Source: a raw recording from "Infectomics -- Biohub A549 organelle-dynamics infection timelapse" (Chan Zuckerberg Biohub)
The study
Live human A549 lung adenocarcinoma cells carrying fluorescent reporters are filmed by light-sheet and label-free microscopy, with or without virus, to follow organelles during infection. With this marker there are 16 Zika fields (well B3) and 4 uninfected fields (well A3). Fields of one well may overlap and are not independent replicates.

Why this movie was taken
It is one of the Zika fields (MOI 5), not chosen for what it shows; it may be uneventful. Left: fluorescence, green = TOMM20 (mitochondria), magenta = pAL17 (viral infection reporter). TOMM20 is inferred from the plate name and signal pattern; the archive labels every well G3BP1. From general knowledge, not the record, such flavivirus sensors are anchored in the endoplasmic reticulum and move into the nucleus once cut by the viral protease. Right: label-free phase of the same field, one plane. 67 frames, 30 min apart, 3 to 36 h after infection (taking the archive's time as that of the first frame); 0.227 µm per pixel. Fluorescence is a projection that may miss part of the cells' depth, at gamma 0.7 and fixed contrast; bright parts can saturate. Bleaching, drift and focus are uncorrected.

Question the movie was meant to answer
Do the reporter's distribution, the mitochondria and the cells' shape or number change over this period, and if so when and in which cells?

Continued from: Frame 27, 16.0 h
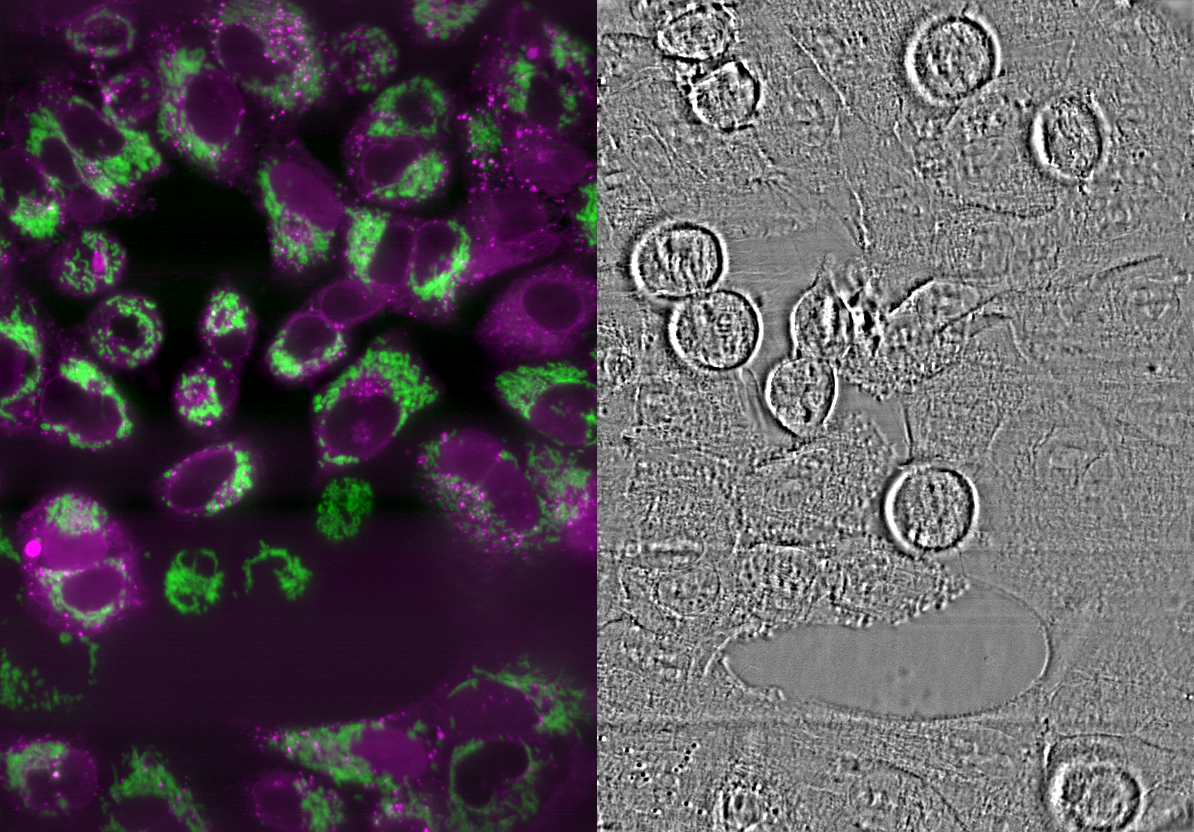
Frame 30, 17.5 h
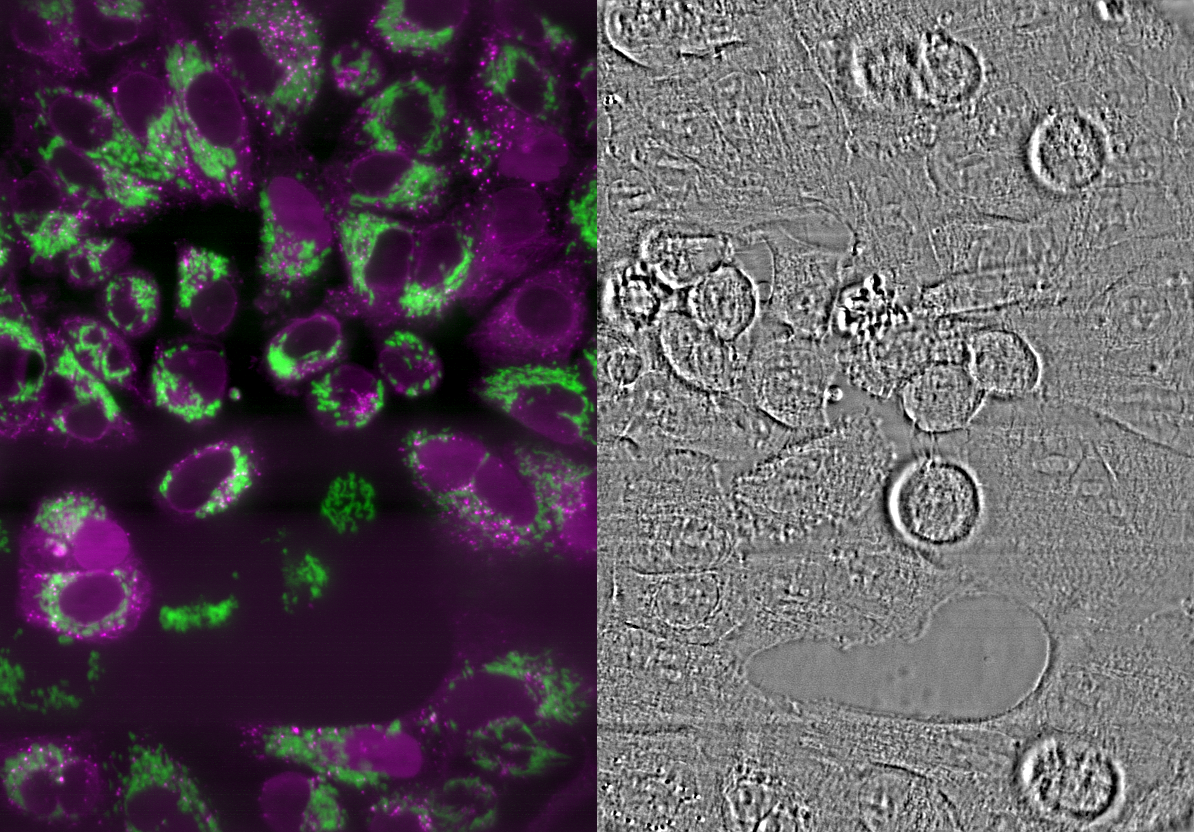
The mitotic wave completes more divisions. The large cell right of the elongated cell's daughters, whose nucleus had already gained pAL17, goes from flat at 16.0 h to round at 16.5 h, blebs as it splits at 17.0 h and becomes two round daughters by 17.5 h, each inheriting short mitochondria. Its spindle assembly and checkpoint therefore seem unimpaired. Of the two left neighbours, the lower divides by 17.0 h; the upper keeps its central pAL17 patch until then, losing it at 17.5 h as blebbing bodies appear, probably cytokinesis. This timing supports transient reporter association with chromosomes or spindle membranes. Near the top a rounded cell that earlier had a large, lobed nucleus blebs and begins to split, while the long-compact upper-right cell stays round.

The second reporter-poor cell's daughters flatten as the large gap narrows, but the first remains a sphere, consistent with failed division.

pAL17 now fills several nuclei smoothly: the one above the smaller gap, the elongated cell's below the large gap and the upper TOMM20-poor sister's exceed their cytoplasm about 1.6–1.8-fold, and the upper nucleus of the reporter-rich pair brightens more slowly. Neighbours keep dark nuclei with ER rims, and so do uninfected cells, so protease cleavage is now likely in this subset.

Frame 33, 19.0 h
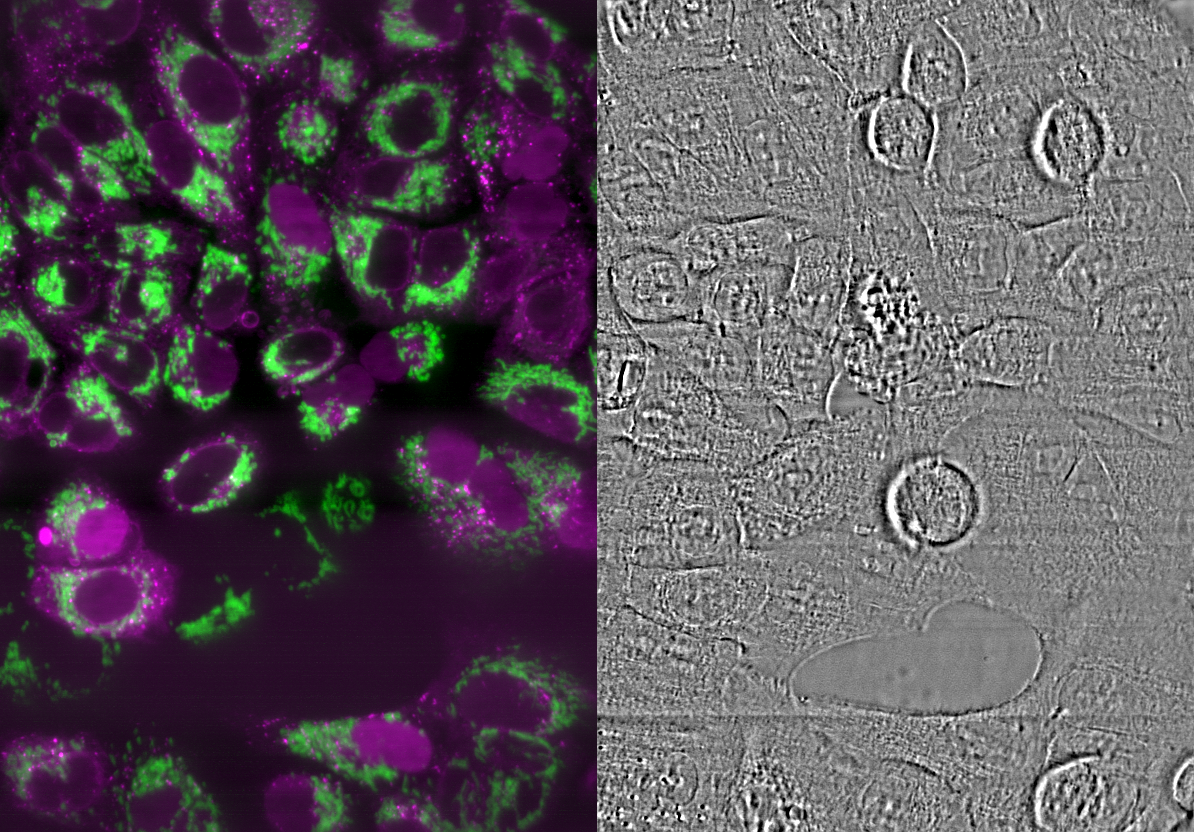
The viral protease sensor now gives good evidence of cleavage, because pAL17 stays in or builds up inside particular nuclei. The last-divided daughters right of the elongated cell's pair flatten from 18.0 h, and their nuclei fill progressively until they outshine the cytoplasm, probably by importing freed reporter as the nuclear envelope re-forms; their mother's nucleus was already filling before mitosis. Thickness should be falling in these spreading cells, and daughters farther left, also just out of mitosis, keep dimmer nuclei, so division alone explains it poorly. The nuclei already flagged stay filled or brighten further: the upper one of the reporter-rich pair is now nearly twice its cytoplasm, and the upper TOMM20-poor sister's has doubled since 13.5 h. Uninfected nuclei stay darker than their cytoplasm over the same hours, so uncut soluble reporter explains this poorly.

In the reporter-rich pair's upper cell, pAL17 also condenses into a very bright body at the margin, perhaps aggregated or collapsed ER.

The second reporter-poor cell's daughters regain threadlike mitochondria, whereas the first stays spherical with curled, ring-like ones, suggesting stress. The long-compact upper-right cell is still rounded, while its neighbour's daughters separate.

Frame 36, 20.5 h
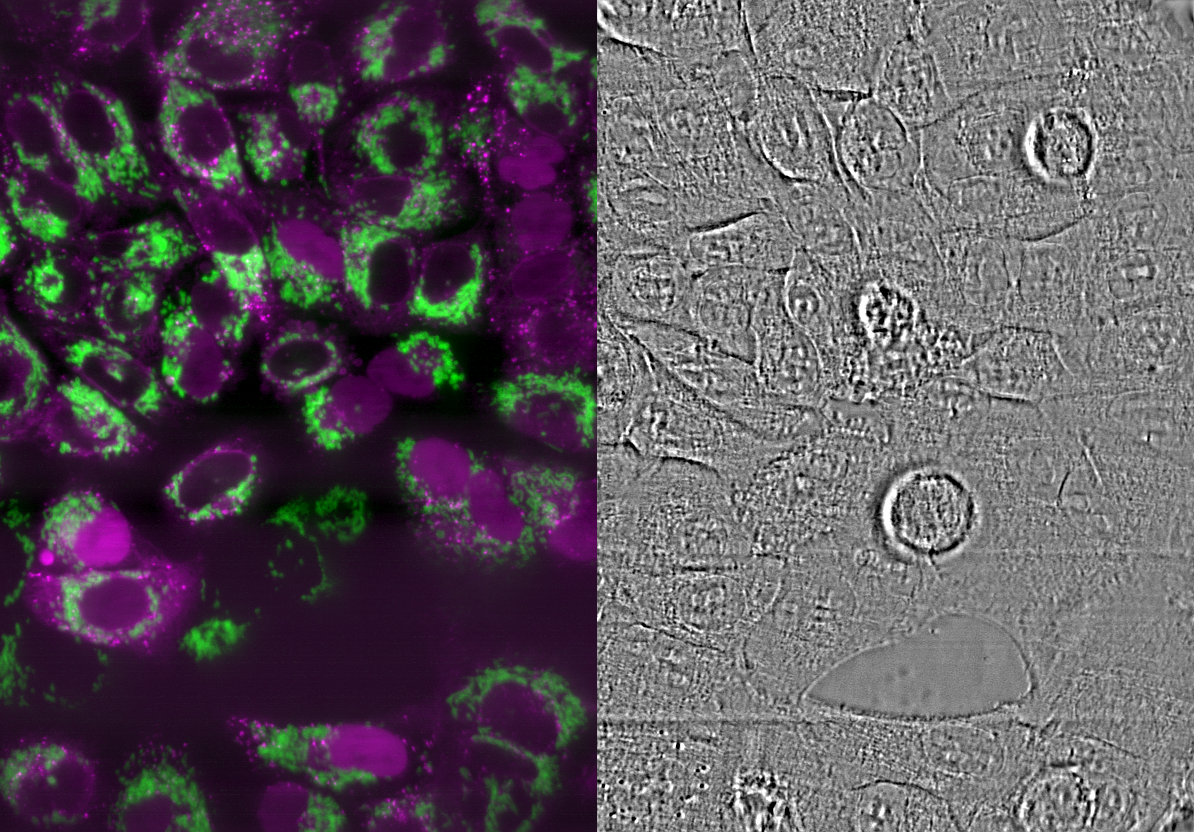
More cells release the viral sensor, one after another. The upper TOMM20-poor sister at the right now has a bilobed nucleus holding more than twice the pAL17 of its cytoplasm, and her sister's nucleus, dark until about 18 h, passes its cytoplasm between 19.5 and 20.5 h. So two cells probably born of one division respond about four to five hours apart. They may have met different virus doses, or resisted for different times. The reporter-rich pair's upper cell, the elongated cell below the large gap and the recently divided pair keep strong nuclear signal. The elongated cell's two daughters by the smaller gap, whose mother's nucleus was dark, also fill evenly as their nuclei enlarge. Most other nuclei stay dark with an ER rim.

Beside the smaller gap, a cell with a tight mitochondrial ring, probably the earlier survivor, grows pAL17-bearing blebs from about 19.5 h and its ring thins. Its nucleus stays dark, so this stress shows no sign of protease activity.

The upper daughters flatten by 20.0 h, and an elongated cell migrates with its mitochondria ahead of the nucleus. Both rounded cells persist; the upper-right one shrinks, suggesting prolonged arrest or dying.

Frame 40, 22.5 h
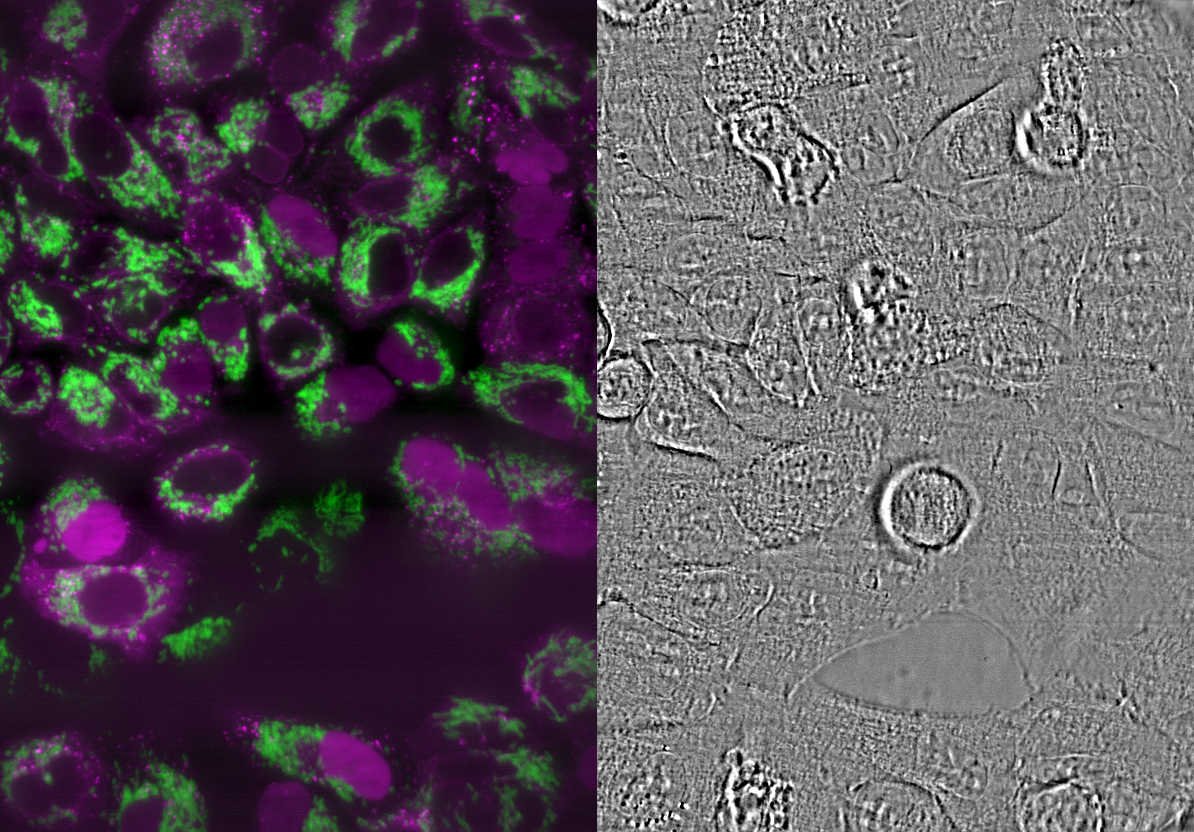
The sensor reaches a third cell in the column at the right: below the two TOMM20-poor sisters, a nucleus that was dark at 19.5 h passes its cytoplasm by about 21–22 h, while the second sister's nucleus climbs to half again its cytoplasm. Protease activity therefore keeps appearing in new cells at different times, as asynchronous infection or a second round from neighbours would give.

Division continues in cells whose nuclei exclude pAL17. A cell near the top left is flat at 20.5 h, but at 21.0 h its dark nucleus shows strand-like pAL17, probably ER or nuclear envelope reorganising in prophase. It is round by 21.5 h, with pAL17 clumped among short mitochondria, and becomes a blebbing, two-lobed body by 22.5 h, probably in cytokinesis. A left-edge cell also rounds and leaves a smaller round cell, possibly a daughter. Lower-right cells retract by 21.5–22.0 h and flatten again by 22.5 h; division or transient detachment could explain this.

The blebbing cell beside the smaller gap loses its blebs by 22.0 h and its mitochondrial network broadens, a recovery at least for now. Strongly filled nuclei stay filled. The reporter-rich cell's marginal body largely disappears by 22.5 h, arguing against a stable aggregate. The reporter-poor sphere persists, while the upper-right rounded cell becomes irregular, consistent with blebbing or death.

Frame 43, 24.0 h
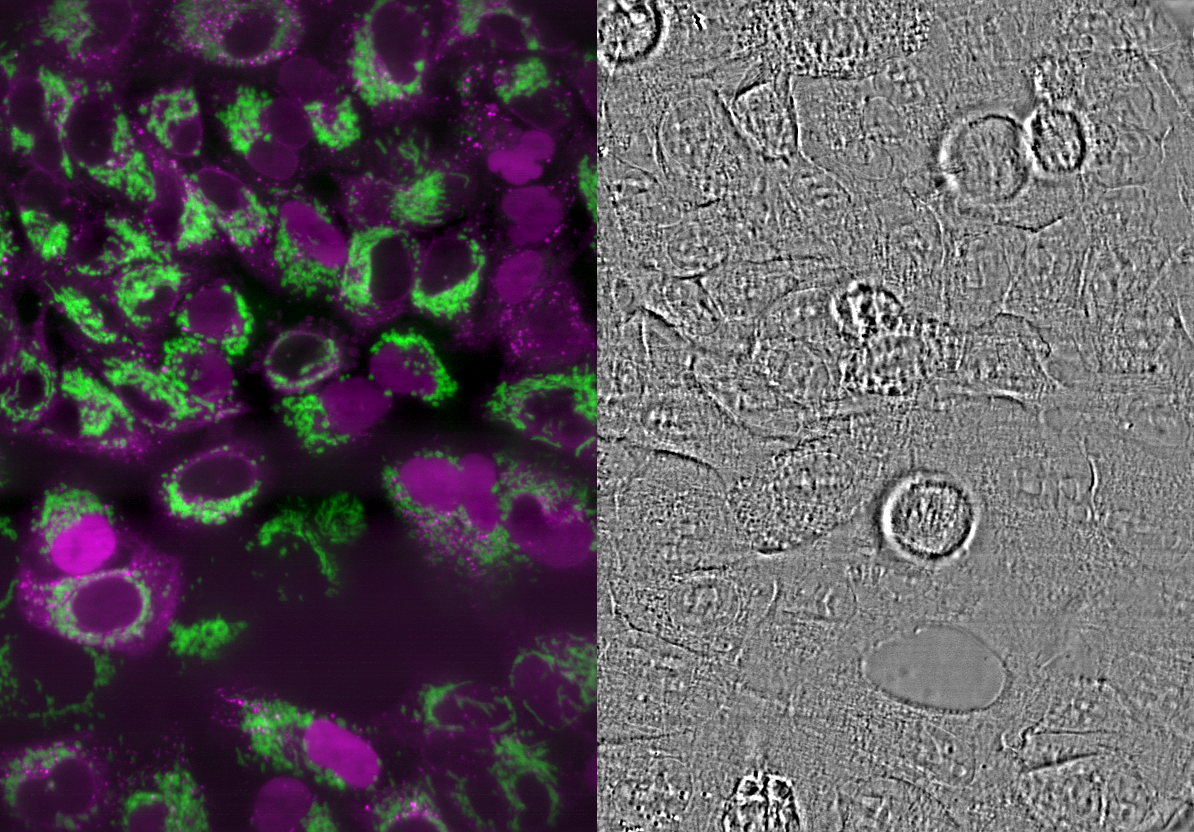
The viral sensor goes on filling new nuclei. The third cell of the right-hand column gains half again as much nuclear pAL17 between 22.5 and 24.0 h, and the nuclei of the daughters born near the top at about 17.5 h now stand out too. The column's top nucleus has been lobed since about 18–20 h and is now deeply so. In the filled pair right of the smaller gap, one nucleus curves around a rounded, mitochondria-poor pocket holding diffuse pAL17. In other cells flaviviruses gather ER into one perinuclear replication compartment (PMC10754076), which could dent a nucleus this way, but lobed nuclei also occur in uninfected cells.

Division finishes in the cell that began mitosis near the top left. Its two lobes are separate round daughters by 23.0 h and flatten one after the other by 24.0 h, regathering their mitochondria beside nuclei that exclude pAL17. Another dark-nucleus cell enters probable mitosis at upper right: flat at 22.5 h, it is round by 23.0 h, its mitochondrial ring breaking into scattered short pieces, and it has not divided by 24.0 h.

The cell beside the smaller gap blebs again by 23.0–23.5 h and its mitochondria thin into a smooth ring, while its nucleus stays dark, so renewed stress is likely without visible cleavage. The reporter-poor sphere is still round after over 13 hours.

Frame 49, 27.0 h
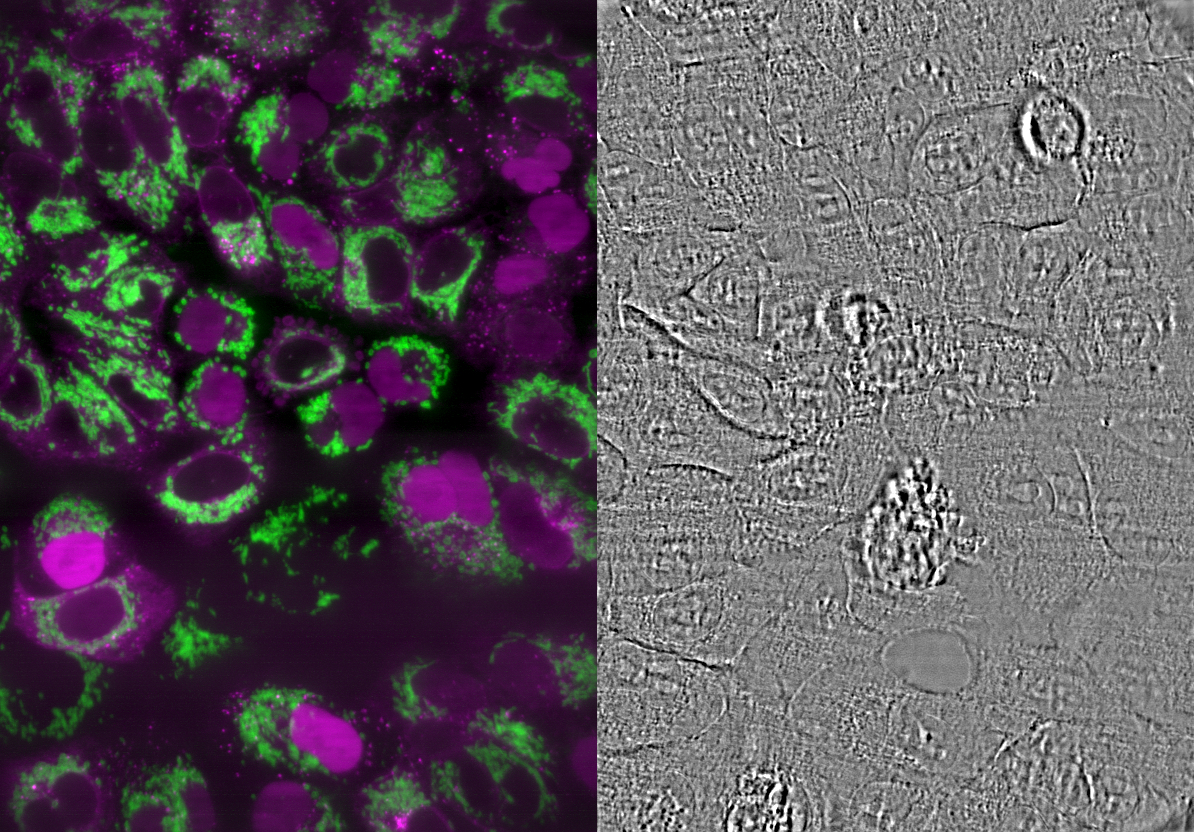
The reporter-poor sphere above the large gap probably dies, ending about 15 hours of rounding after failed mitosis. It elongates at 25.0 h, erupts into large blebs by 25.5 h and is still a rough, blebbing mass at 27.0 h, while its ring-like mitochondria disappear. Such prolonged blebbing favours apoptosis over delayed cytokinesis. Its low reporter level leaves its infection status unknown.

Protease activity keeps appearing: distinctly filled nuclei rise from about eight at 24 h to thirteen at 27 h, and the fourth nucleus of the right-hand column, dark until 24 h, begins to pass its cytoplasm near 26.5 h. Nuclei filled earlier gain more pAL17.

The dark-nucleus cell at upper right divides by 25.0–25.5 h, about two hours after rounding, and its products flatten; one has a loose mitochondrial ring. The blebbing cell beside the smaller gap keeps its blebs and dark nucleus.

In the two pAL17-filled pairs flanking it, mitochondria shorten into rounded beads and the cells compact by 27.0 h, one nucleus now clearly kidney-shaped around a pocket edged by mitochondria, while many dark-nucleus neighbours keep threads. Fission or swelling from infection stress could explain the beads, but other filled cells, such as the elongated one below the large gap, retain a network, so the link is incomplete. The large gap keeps closing.

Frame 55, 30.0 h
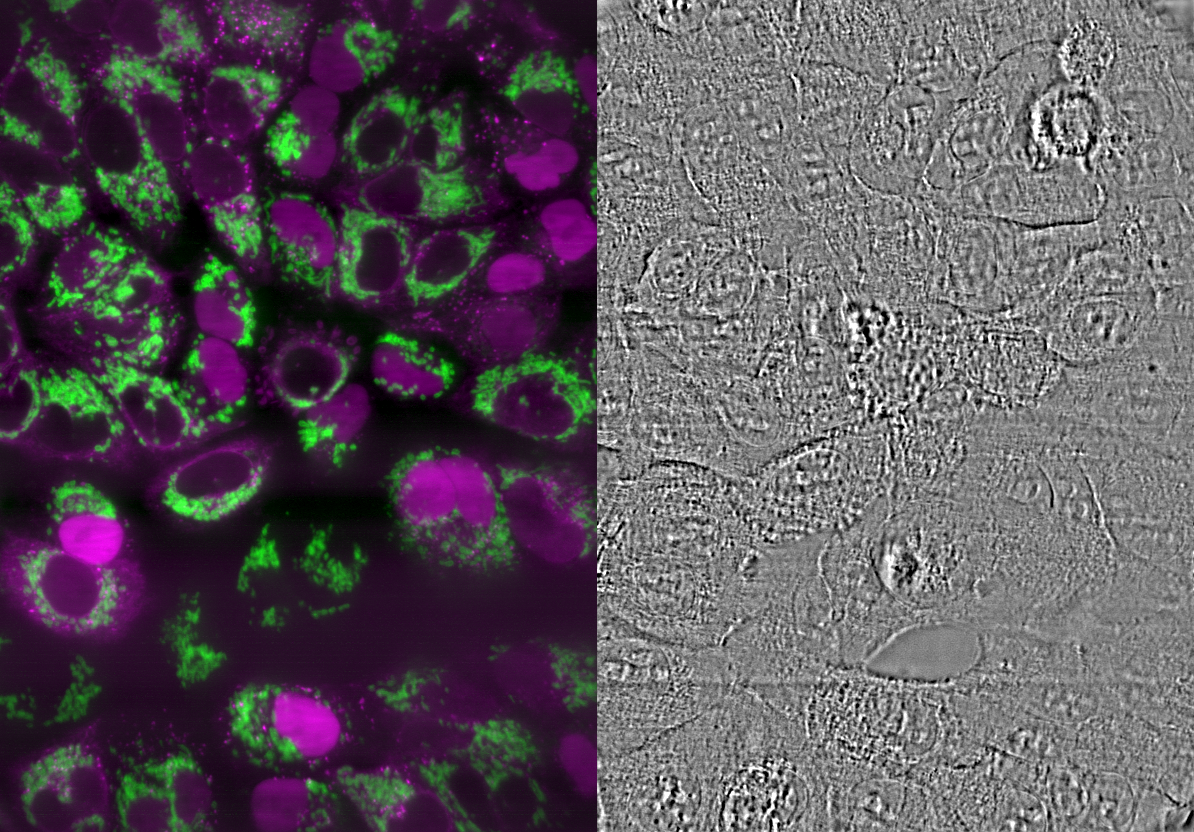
The sensor's spread through the right-hand column is nearly complete: its fourth nucleus rises from just above its cytoplasm at 27 h to about twice it by 30.0 h, while the second and third nuclei, both dark at 18 h, now hold three to four times the pAL17 of their cytoplasm. Nuclei filled earlier stay filled, and the elongated cell's below the large gap is still brightening. Stable, graded accumulation fits continued cleavage and import.

The reporter-poor cell that failed mitosis has probably finished dying. Its blebbing mass partly collapses by 27.5 h and leaves a small dense body by 28.5–30.0 h, as expected if it condenses or sheds fragments. The scattered mitochondria beneath probably belong to flat neighbours, though partial re-spreading of the cell is possible. The upper-right rounded cell develops an irregular, blebbing edge by 30.0 h, and the blebbing cell beside the smaller gap persists with a dark nucleus and a thinner TOMM20 ring.

In the filled pair to its right, the lower cell narrows and gathers its mitochondria on one side. But dark-nucleus cells at the left also lose parallel threads for shorter, thicker pieces between 28.0 and 30.0 h, their nuclei still intact, so fragmentation tracks pAL17 cleavage poorly. No division is clearly completed.

